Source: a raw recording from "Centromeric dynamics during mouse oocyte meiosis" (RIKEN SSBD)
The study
A set of confocal time-lapses of mouse oocytes on SUMO, PIAS ligases, Sgo2 and PP2A at centromeres, and on centromeric cohesion.

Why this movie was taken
It is one of several raw recordings of oocytes expressing mEGFP-tagged PIAS1, PIAS3 or PIAS4, apparently made to follow where each PIAS ligase is during meiosis. This oocyte expresses mEGFP-PIAS3; no drug or other treatment is stated. Left panel: fluorescence, a maximum projection of 17 planes 1.5 µm apart, so depth is lost and overlap of signals may be only apparent. Green is mEGFP-PIAS3. Magenta is not named for this set and is probably H2B-mCherry (chromosomes). Right panel: transmitted light, middle plane only. 0.166 µm per pixel, field 43 µm. 220 frames about 3.03 min apart, 0 to 663.3 min; one frame is missing and black. The stage at the first frame is not recorded. Jumps of the whole field are probably the microscope re-centring. Images are smoothed, gamma 0.8, with one fixed contrast per channel; a weak channel can show mostly background, and bleaching is uncorrected. The recording was not selected for what it shows.
Question the movie was meant to answer (inferred): where is mEGFP-PIAS3 in the oocyte, relative to the magenta signal, and does its distribution or brightness change over the recording?

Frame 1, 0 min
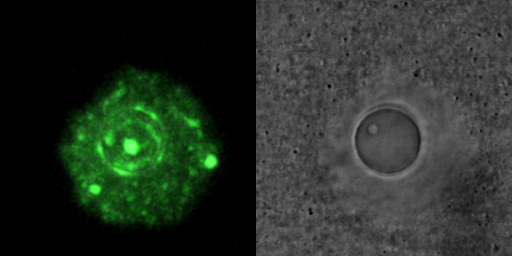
The oocyte is still in prophase I, with its germinal vesicle intact; an intact envelope alone cannot show whether its arrest is already being released. In transmitted light, smooth nucleoplasm about 26 µm across lies within granular cytoplasm and surrounds one compact nucleolus about 11 µm wide, which contains a small vacuole-like inclusion. In mouse oocytes generally, high cAMP keeps CDK1 inactive during arrest. Once that brake is released, CDK1 breaks down the envelope, the bivalents condense and a spindle forms. Separase then cleaves arm cohesin at anaphase I, while Sgo2–PP2A protects centromeric cohesin.

PIAS3 is a SUMO E3 ligase, and the movie asks where it resides before and during these divisions. For now mEGFP-PIAS3 is strongly nuclear: it fills the nucleoplasm and drops sharply at the nuclear edge, consistent with active import. It is enriched in arcs tracing the nucleolar surface, where heterochromatin and centromeres often gather in oocytes, in a few large bright foci, and in dozens of finer spots and short strands. The brightest focus overlies the nucleolus, but in this projection it may sit on the upper or lower surface rather than inside. The presumed H2B signal is faint, yet it shows the same rim and the same largest foci, so these are probably chromatin, such as chromocentres, although mEGFP bleed-through could add to the match.

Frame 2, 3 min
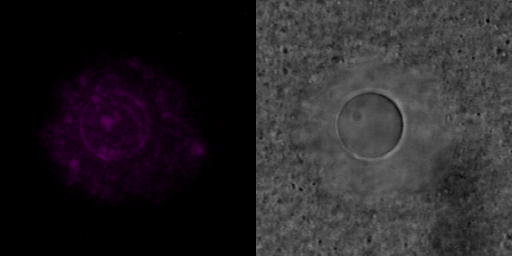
The oocyte remains at the germinal vesicle stage: transmitted light still shows clear nucleoplasm around a compact nucleolus. The complete absence of mEGFP-PIAS3 signal is almost certainly a missing exposure. Nuclear release would have diluted it into the cytoplasm, and degradation would be unlikely to leave no trace in 3 min, so this time point says nothing about PIAS3 behaviour.

With that signal absent, the presumed H2B becomes easier to read, and it is as bright as at 0 min. It outlines the nucleolar surface and marks a patch over the nucleolus and two peripheral foci, closely matching where PIAS3 was enriched at 0 min. This favours chromatin, probably chromocentres, over separate nuclear bodies for the main PIAS3 foci. The signal is faint, however, and mEGFP bleed-through could produce the same match. If it is the same focus, the patch over the nucleolus has shifted about 2 µm relative to the nucleolar outline, perhaps as the nucleus or nucleolus turned slightly; chromosome condensation is not evident.

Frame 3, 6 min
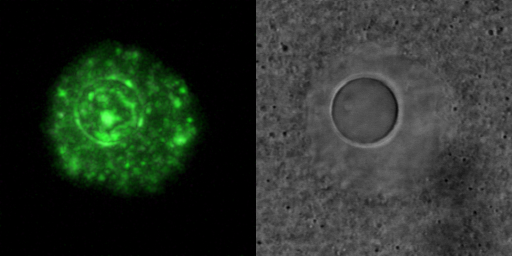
The oocyte keeps its germinal vesicle intact and holds mEGFP-PIAS3 inside it. The ligase is again concentrated in the nucleus, with almost none detectable in the cytoplasm. Its return in the same kind of pattern confirms that the dark 3 min time point was a missing exposure. PIAS3 again forms a rim at the nucleolar surface, a bright mass and curved strands projected over the nucleolus, and scattered foci. The presumed H2B shows the same rim, mass and foci at this same moment, supporting chromatin enrichment, though bleed-through remains possible.

The nucleolus has shifted by about 2.5 µm, but the whole nucleus has moved about 1.5 µm in the same general direction, so most of this is displacement of the nucleus or the field. About 1 µm is left over, and the bright mass projected over the nucleolus moved less than its outline, so the nucleolus may also roll or drift slightly inside the nucleus. The vacuole-like inclusion has largely left the focal plane, which fits such a turn. In mouse oocytes, actin- and microtubule-driven cytoplasmic forces can agitate the nuclear interior; this movie does not identify the force.

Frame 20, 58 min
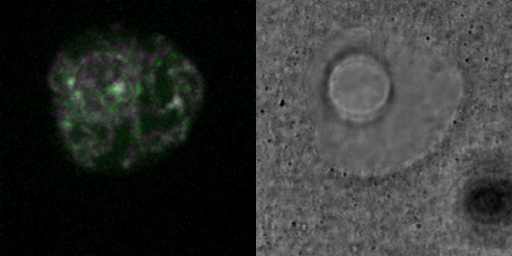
The oocyte is leaving prophase arrest: its nuclear envelope is losing its permeability barrier, early in germinal vesicle breakdown. mEGFP-PIAS3 stays nuclear and undiminished until about 48 min, keeping its nucleolar rim, the same few large foci and dozens of finer spots, while PIAS3-poor gaps open between strands. From 52 min its nuclear signal falls at every time point, to a little over a third of the 48 min level by 58 min. Over the same minutes the cytoplasm rises clearly above its earlier near-background level, as expected if the ligase spreads through a volume perhaps 25-fold larger; some degradation is not excluded. The smooth nuclear region and nucleolus are still visible, so leakage precedes full disassembly. In other oocytes, CDK1-driven pore disassembly similarly opens the envelope before it collapses.

Residual PIAS3 coincides with the brightest presumed H2B, suggesting a chromatin-bound fraction. That H2B signal persists despite the PIAS3 loss, making bleed-through an unlikely main source. Its meshwork around empty spaces suggests chromatin condensing, though discrete bivalents are not resolved.

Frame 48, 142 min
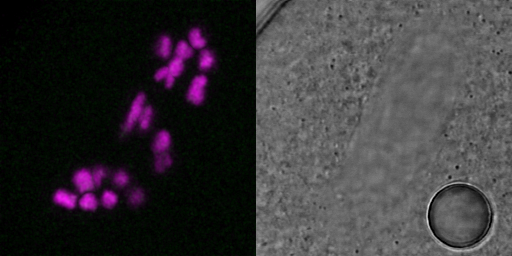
The oocyte completes germinal vesicle breakdown, condenses its chromosomes and builds an elongated spindle in early meiosis I. The nucleolus shrinks at 64 min and is gone by 67 min, as the nuclear outline fades. The chromatin then contracts, by 73 min, into thick strands in a hollow shell about 20 µm wide. Discrete bodies, probably bivalents, emerge by 85–100 min. From about 105–115 min an organelle-poor zone, probably the unlabelled spindle, lengthens, and the chromosomes spread about 35 µm along it. They now form two end groups with a few between.

This is probably not anaphase: roughly 17–20 bodies are resolvable, nearer 20 overlapping bivalents than 40 separated homologs, and anaphase I usually comes hours later. More likely, early spindle elongation carried unaligned bivalents poleward; whether PIAS3 overexpression contributes is unknown.

The soluble mEGFP-PIAS3 pool finishes leaving the nucleus by 61–64 min, but a weak signal stays on the chromatin. From about 75 to 142 min it holds nearly steady above the neighbouring cytoplasm while H2B brightens, so bleed-through alone is an unlikely source. No centromeric foci stand out. The cytoplasmic sphere is probably an injection oil droplet, not the nucleolus.

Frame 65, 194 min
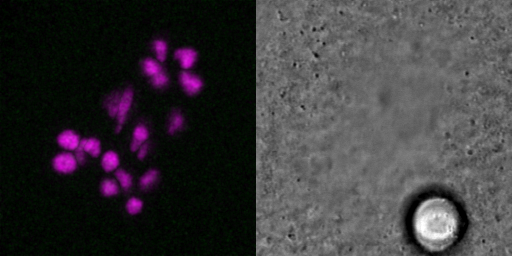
The oocyte remains in prometaphase I, with chromosome alignment still incomplete. The presumed H2B marks about 17–19 separable bodies, without the doubling expected if homologs had separated. They spread to about 38 µm by 161 min, then draw back to just under 30 µm by 194 min as the end groups move closer. More bodies now occupy the middle, but two loose clusters persist and no compact plate forms. This weakens anaphase further and fits slow, partial congression.

Several central bivalents are drawn out along the long axis, as expected when kinetochores of paired homologs are pulled toward opposite poles while arm cohesion still holds them. The spindle itself may be shortening or widening: its organelle-poor zone becomes broader and less distinct. Because the oil droplet changes focus between 161 and 170 min, tilting could also contribute to the apparent shortening.

Weak mEGFP-PIAS3 signal still overlies many chromosomes, but it is declining: its excess over the neighbouring cytoplasm drops by roughly 40% between 142 and 194 min, while H2B does not fade to match. Release, degradation or bleaching could each explain this, and no centromeric foci are resolved.

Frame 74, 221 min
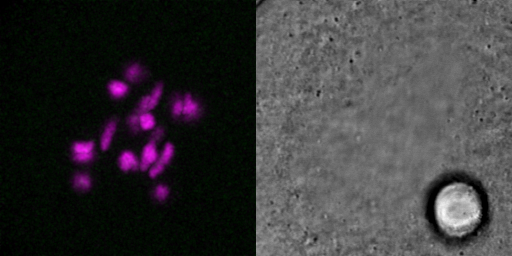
The oocyte is still in prometaphase I, but congression has advanced: bivalents are leaving the polar groups and coming under tension near the spindle middle. The chromosome spread shrinks from just under 30 to about 24 µm. Between about 206 and 218 min both end groups loosen, and compact bodies give way to slender ones beside or between them. One rod appears next to a polar cluster by 218 min, and several central bodies now lie roughly parallel to the long axis.

This is probably biorientation: homologous kinetochores attach to opposite poles and stretch a bivalent still linked by crossovers and arm cohesin. Homolog separation should widen the gap between groups, so continued convergence argues against anaphase. Several compact or blurred bodies remain outlying, and no plate has formed. The oil droplet keeps a similar focus, offering little support for tilting, though rotation in depth could still contribute.

Weak mEGFP-PIAS3 signal still overlies the chromosomes at about its 194 min level, without distinct foci.

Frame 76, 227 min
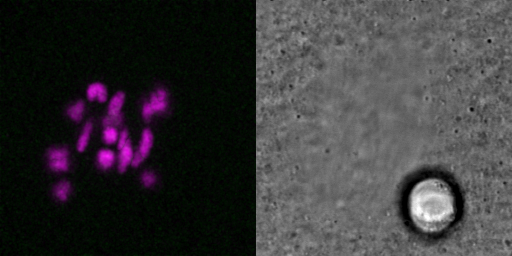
The oocyte remains in prometaphase I, but more of its bivalents are probably becoming bioriented on a common axis. Rods near the spindle middle draw straighter and more parallel, forming a loose belt about 10 µm wide across their shared axis, perhaps an early metaphase plate. Several bodies still lie on both sides of it. The outermost ones are closer along this axis, with their separation falling from about 20 to 17 µm, mainly because the two bodies on one side come inward. These brighten or fade as they move, so they also change depth and their identities are uncertain.

One of them now opens into a horseshoe with its two arms facing the belt. It is probably a bent bivalent seen from a new angle, though both its kinetochores could be facing one pole. The rods and several outliers also turn roughly 10° together, suggesting that the spindle rotates slightly, so some of the apparent convergence may be tilt.

No homolog separation is visible, and the weak mEGFP-PIAS3 signal over the chromosomes does not change clearly.

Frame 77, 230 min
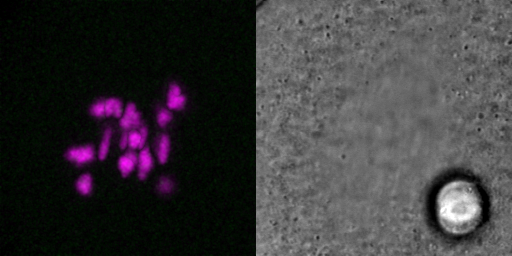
The oocyte remains in prometaphase I, and congression advances on one flank of the spindle. After allowing for the re-centring, the horseshoe-shaped body on one side of the belt and two outliers on the other each move roughly 1.5–2 µm inward. Along the rod axis, the gap between that flank's outermost bodies falls from about 17 to 13 µm. The opposite flank does not close up, so bivalents are probably attaching and congressing individually rather than moving as one set.

Rods on both sides of the belt straighten or turn by roughly 5–15° in the same direction, which again suggests spindle rotation. Rotation alone would not bring both ends of one flank inward, so some real congression is likely. Changes in brightness and overlap still point to movement in depth or a shift of the imaged planes. The far cluster resolving into two bodies is therefore weak evidence for homolog separation.

The mEGFP-PIAS3 signal over the chromosomes stays weak and diffuse.

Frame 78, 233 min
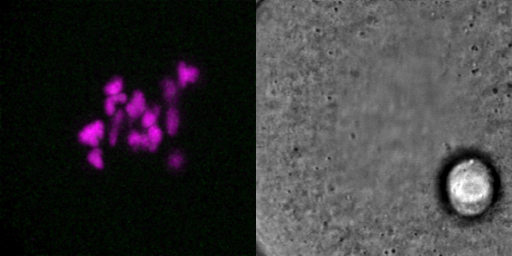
The oocyte remains in prometaphase I, with its bivalents still moving one at a time rather than as a set. The clearest change is in the pair of bodies on the flank where congression was advancing. After allowing for the re-centring, the pair swings from side by side to end on end along the rod axis. The body now nearer the belt has moved roughly 3–4 µm inward and forms a hook beside a rod's end. About 1 µm/min fits spindle-driven transport, such as sliding along microtubules or capture by the opposite pole, but identities in the pair are uncertain.

The other flank's outermost bodies stay about 14–15 µm apart, so congression there has stalled. Central bodies draw closer, while one slender rod fades almost completely, probably by moving in depth or out of the imaged planes. No homolog separation is evident.

mEGFP-PIAS3 remains a weak, diffuse signal over the chromosomes, with no distinct focus on the moving ones.

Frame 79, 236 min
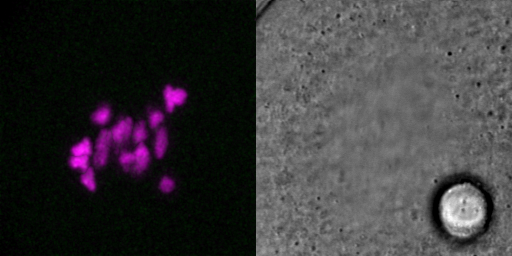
The oocyte remains in prometaphase I, but its belt probably gains another bivalent. The hooked body that had moved inward is no longer separate, and the slender rod beside it is now nearly twice as wide. The simplest reading is that the two lie side by side or overlap in projection, as expected if the hooked bivalent has aligned and come under tension; movement in depth could also hide it.

Two bodies on the same side of the belt, the former partner of the hooked one and a small one beside the far rod, move roughly 1 µm inward relative to the other chromosomes. A central compact body gives way to a slimmer one roughly parallel to the rods. The outermost bodies on the stalled flank stay about 14–15 µm apart, so alignment is still uneven. The lateral cluster now shows a cleft, more likely neighbouring bivalents resolved by a focus change than homologs separating.

mEGFP-PIAS3 shows only a weak, diffuse chromosomal signal.

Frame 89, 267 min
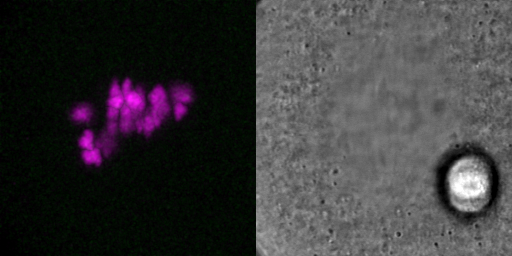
The oocyte is still in prometaphase I but close to a rough metaphase plate, as more bivalents come into the belt and remain stretched across it. Early on, the outlier on one flank apparently crosses about 5 µm to the belt's end in 6 min, fast enough for spindle-driven transport, though its identity is uncertain. Another, on the opposite flank, drifts in more slowly and merges with the belt between 257 and 267 min.

Alignment is also reversible. By 242 min one body leaves the lateral cluster, moves outward and is still unaligned, supporting neighbouring bivalents as the source of the earlier cleft. Another body lies below the belt at 251–260 min and is no longer separate at 267 min. Unstable attachments probably allow such corrections. The belt slants across its rods, so the plate remains uneven, and no homologs separate.

Chromosomal mEGFP-PIAS3 is now at its weakest so far: its excess over cytoplasm, relative to H2B, is about a third of that at 75 min. This shows that the bound pool has declined, although a trace remains.

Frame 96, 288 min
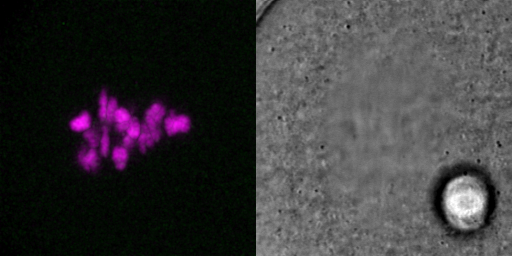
The oocyte remains in prometaphase I, its belt still being rearranged rather than tightening into a plate. The chromosomes keep an axial spread of about 14 µm and a belt length of about 20 µm. The belt's two ends become more level across the rod axis, reducing its slant, but gaps open within it. One bivalent projects from the belt's edge at 282 min and is distinct by 288 min, probably shifting poleward or emerging from overlap in depth.

At one end, two bodies stacked along the rod axis abruptly become a side-by-side, partly merged pair between 279 and 282 min. They may be reorienting as attachments are corrected, though rotation in depth could look similar. Near the other end, slender rods lie end to end by 285–288 min. They could be two bivalents in line or one strongly stretched, so they do not establish homolog separation.

The chromosomes and oil droplet shift together, giving no evidence of spindle migration. Chromosomal mEGFP-PIAS3 stays near its low level, weak and diffuse.

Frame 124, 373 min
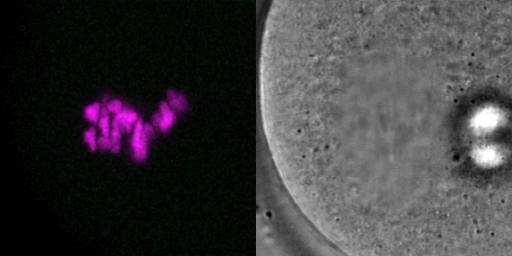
The oocyte stays in prometaphase I, still without a stable metaphase plate, while its spindle may have begun moving off-centre. Between 303 and 357 min the bivalents pack into a tighter belt of mostly parallel rods, apart from a temporary slant near 330 min. By 373 min most span only about 10 µm along the spindle axis. One end of the belt then bends poleward into an oblique arm, and its outermost body dims, so some of this is movement in depth. The single set, without two separating groups, argues against anaphase about 5 h after envelope breakdown, not unusually late for mouse.

The near cortex enters view, and its distance from the chromosomes' centre seems to shrink by roughly 5 µm from 303 to 373 min. Actin-driven spindle migration is plausible, but oocyte rotation could mimic it, especially as this approach is across the spindle axis. The oil droplet shifts relative to the chromosomes and defocuses into two lobes, also suggesting rotation or cytoplasmic flow.

The weak mEGFP-PIAS3 signal over the chromosomes rises slightly, about in step with the compacting, brightening H2B, so it does not by itself show new recruitment.

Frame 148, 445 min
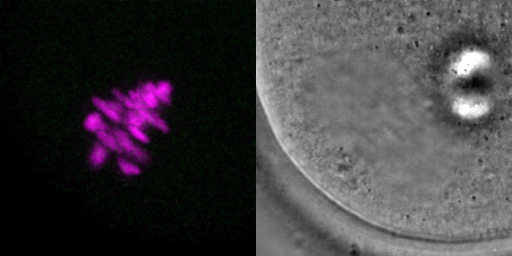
The oocyte remains in meiosis I with its homologs joined, while its spindle turns and probably moves closer to the cortex. The oblique chromosome arm rejoins the others by about 397–409 min, giving a belt of slender, parallel rods, probably bioriented bivalents under tension. The plate is still loose: compact bodies remain at its ends and edges, and no two sets separate.

From about 397 min the rods turn together, by roughly 45° at 445 min. The organelle-poor zone and its faint fibre-like streaks swing with them, so the whole spindle is turning. Its chromosomes come to about 15 µm from the nearest cortex, from nearly 20 µm, while the oil droplet seems to keep its place relative to the oocyte outline. This makes whole-oocyte rotation less likely and favours actin-driven migration, although tilt is not excluded. The spindle axis now lies roughly parallel to the nearest cortex, so no pole points at it.

mEGFP-PIAS3 stays weak over the chromosomes, changing little and showing no distinct centromeric foci.

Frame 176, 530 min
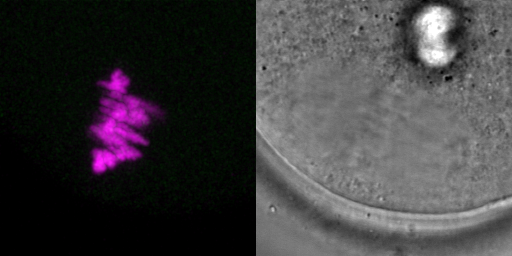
The oocyte is still in meiosis I about 8 h after envelope breakdown, with its bivalents gathering into a more complete metaphase-like plate. One body stands clear of the belt at 460–472 min, moves closer by 488–515 min and is no longer separate at 530 min. It is probably a bivalent drifting poleward and then realigning, although overlap in depth could hide it. Most others stay as parallel, stretched rods, and no second chromosome set appears. The spindle checkpoint may still be delaying separase, but this movie does not report its activity.

The spindle's approach to the cortex has nearly stalled: its chromosomes close in by only about 1–1.5 µm, to roughly 13 µm, with the rods still roughly parallel to the cortex. The rods turn by about 20°, and the oil droplet swings around them in the same direction. This favours rotation of the whole oocyte here, so the earlier turn may also have been less purely spindle-driven than I suggested.

The weak mEGFP-PIAS3 signal over the chromosomes edges up slightly, without distinct foci.

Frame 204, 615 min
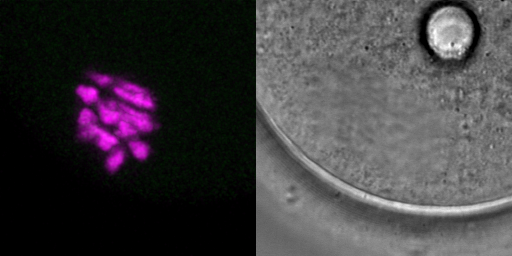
The oocyte is still in meiosis I about 9 h after envelope breakdown, and its rough plate has loosened instead of proceeding to anaphase. The plate becomes shorter and broader by 572–588 min. By 615 min its bivalents span about 15 µm along the spindle axis, against 11–12 µm at 530–566 min, with compact bodies leaving gaps on the flank opposite several elongated rods. These bodies may be bivalents drifting poleward or rods seen nearer end-on. The flanks are unequal, bodies still bridge the middle and their number has not clearly doubled, so homolog separation is unlikely. The gathering I noted at 530 min was therefore not lasting.

The chromosomes also come closer to the cortex, from about 13 to 10–11 µm. The rods turn nearly level by 588 min, then swing back by roughly 15–25°. The oil droplet resolves into one sphere between 572 and 588 min, so oocyte rotation or refocusing contributes to these changes, although broadening had begun earlier. Persistent misalignment could sustain the spindle checkpoint; PIAS3 overexpression or imaging stress could also contribute.

The weak mEGFP-PIAS3 signal over the chromosomes grows by roughly 40% in total, and the cytoplasm brightens slightly. Continued translation of injected mRNA could supply it; a focus change may add to it.

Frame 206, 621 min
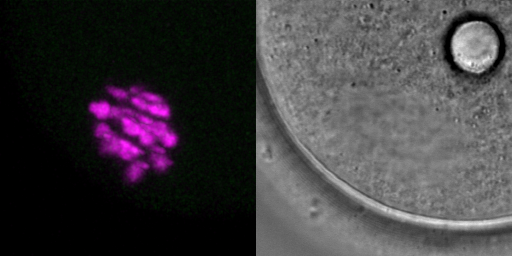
The oocyte remains in metaphase-like meiosis I, with bivalents turning into line with the spindle and stretching further rather than separating. The chromosome group lengthens only slightly, by no more than about 1 µm along the spindle axis, but its interior becomes more ordered. Two central bodies that were offset now join in a row parallel to the neighbouring rods, and a thin strand becomes visible between the compact body at one flank and the middle. It may be one stretched bivalent, although a neighbour overlapping in depth would look the same.

Because chromatin still spans the middle and no axis-wide gap opens, anaphase is not established; such a small lengthening could be tension or tilt. The two bodies at the far end blur and dim, probably moving in depth, and the oil droplet sharpens, so the imaged depth has changed somewhat.

The chromosomes stay about 10–11 µm from the cortex, giving no sign of further migration. mEGFP-PIAS3 remains weakly visible over them at an unchanged level, without distinct foci.

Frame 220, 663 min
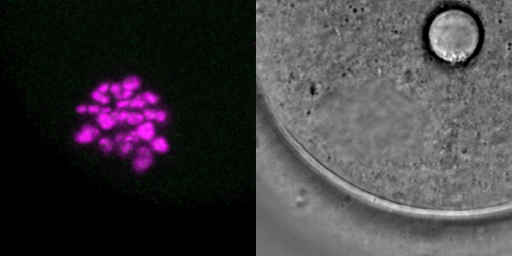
The oocyte ends the recording still in meiosis I, about 10 h after envelope breakdown, with its bivalents loosening and resolving into beaded rows rather than segregating. From about 642–648 min compact rods become strings of smaller bodies. By 657–663 min roughly 23–25 are separable, more than before but well short of 40 homologs. These beads are probably lobes or homologs of stretched bivalents, though some could be homologs already apart. A sharper or shifted focus could add to the effect.

An outlying body moves poleward by 642–648 min and the group widens slightly, from about 16 to 17.5 µm by 657 min; the spread is back near 16 µm by 663 min. With bodies still filling the middle, no anaphase gap is visible. The rods turn nearly level, as does the whole group, while its distance from the cortex stays about 10–11 µm.

Misalignment could be prolonging checkpoint arrest, but weakened cohesion is also possible. mEGFP-PIAS3 is still weak and diffuse on the chromosomes, but brighter than in mid-prometaphase: relative to H2B its excess over cytoplasm is nearly twice that at 240–270 min. The cytoplasm has brightened too, so slow new synthesis and some rebinding are plausible; distinct centromeric foci are not resolved.

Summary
A mouse oocyte leaves prophase arrest when CDK1 activity opens the nuclear envelope; a spindle then captures bivalents and aligns them until the checkpoint permits separase to cut arm cohesin. Only chromosomes and mEGFP-PIAS3 are labelled here, so the regulators are inferred.

The oocyte starts with an intact nucleus full of PIAS3. From 52 to about 61 min the nuclear pool disperses, and by 67 min the nucleolus is gone and the nuclear outline is fading. Bodies that are probably bivalents resolve by 85–100 min, then spread along an elongating organelle-poor zone, reaching about 38 µm by 161 min. From about 170 min they draw together, largely one by one, many stretching into parallel rods, as expected for biorientation. A loose belt forms but is repeatedly rearranged. The chromosomes come within about 10–11 µm of the cortex, through spindle migration, oocyte rotation or both. By 663 min, about 10 h after envelope breakdown, no clear anaphase or polar body has appeared, and rods have become beaded rows.

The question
Largely answered for meiosis I before anaphase. Until 48 min mEGFP-PIAS3 fills the nucleus and is enriched around the nucleolus and in foci that match the presumed H2B in the same images. Its nuclear signal then falls to a little over a third by 58 min and below a tenth by 61 min, while the cytoplasm brightens severalfold, so dilution on envelope breakdown explains much of the loss. A weak signal stays on chromosomes throughout. It is steady from 75 to 142 min, falls to about a third relative to H2B by 240–270 min, then nearly doubles by 663 min as the cytoplasm also brightens. These changes relative to H2B argue against simple bleed-through, though a constant small contribution is not excluded. No centromeric foci are resolved. Degradation, bleaching and new synthesis are not separated, and anaphase and meiosis II are not covered; in another oocyte of the same set, mEGFP-PIAS3 appears in bright chromosomal foci and between the separated chromosome sets after anaphase I.

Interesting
1. A weak PIAS3 pool persists on condensed chromosomes, dips in prometaphase and slowly recovers. It could be true rebinding, supplied by translation of injected mRNA, or partly a change in depth. The course is fairly clear, its cause uncertain. Photobleaching recovery, a translation inhibitor and an H2B-only oocyte to measure bleed-through would help.

2. Chromosomes spread widely along the spindle, then congress singly and never settle into a stable plate. Unstable kinetochore attachments could sustain the checkpoint. I am fairly confident of the misalignment, but not of its cause. A second mEGFP-PIAS3 oocyte reached anaphase about 7 h after breakdown and a PIAS4 oocyte nearly 10 h after, while a PIAS1 oocyte also had no anaphase by the end, so the delay is neither universal to PIAS3 nor unique to it. Compare uninjected, mEGFP-only and unimaged oocytes, follow kinetochores and Mad2, and test release with an Mps1 inhibitor.

3. Rods become beaded rows from 642–648 min, with about 23–25 separable bodies. This could be stretched bivalents resolving into lobes, or some homologs separating as cohesion weakens during the long delay. It does not resemble ordinary anaphase: in the PIAS4 oocyte the sets drew several micrometres apart within 3–6 min, whereas here the spread stays near 16–17 µm. Confidence is low, because focus and rotation change. Chromosome spreads with centromere and Rec8 staining, including catalytically inactive PIAS3, would distinguish these.

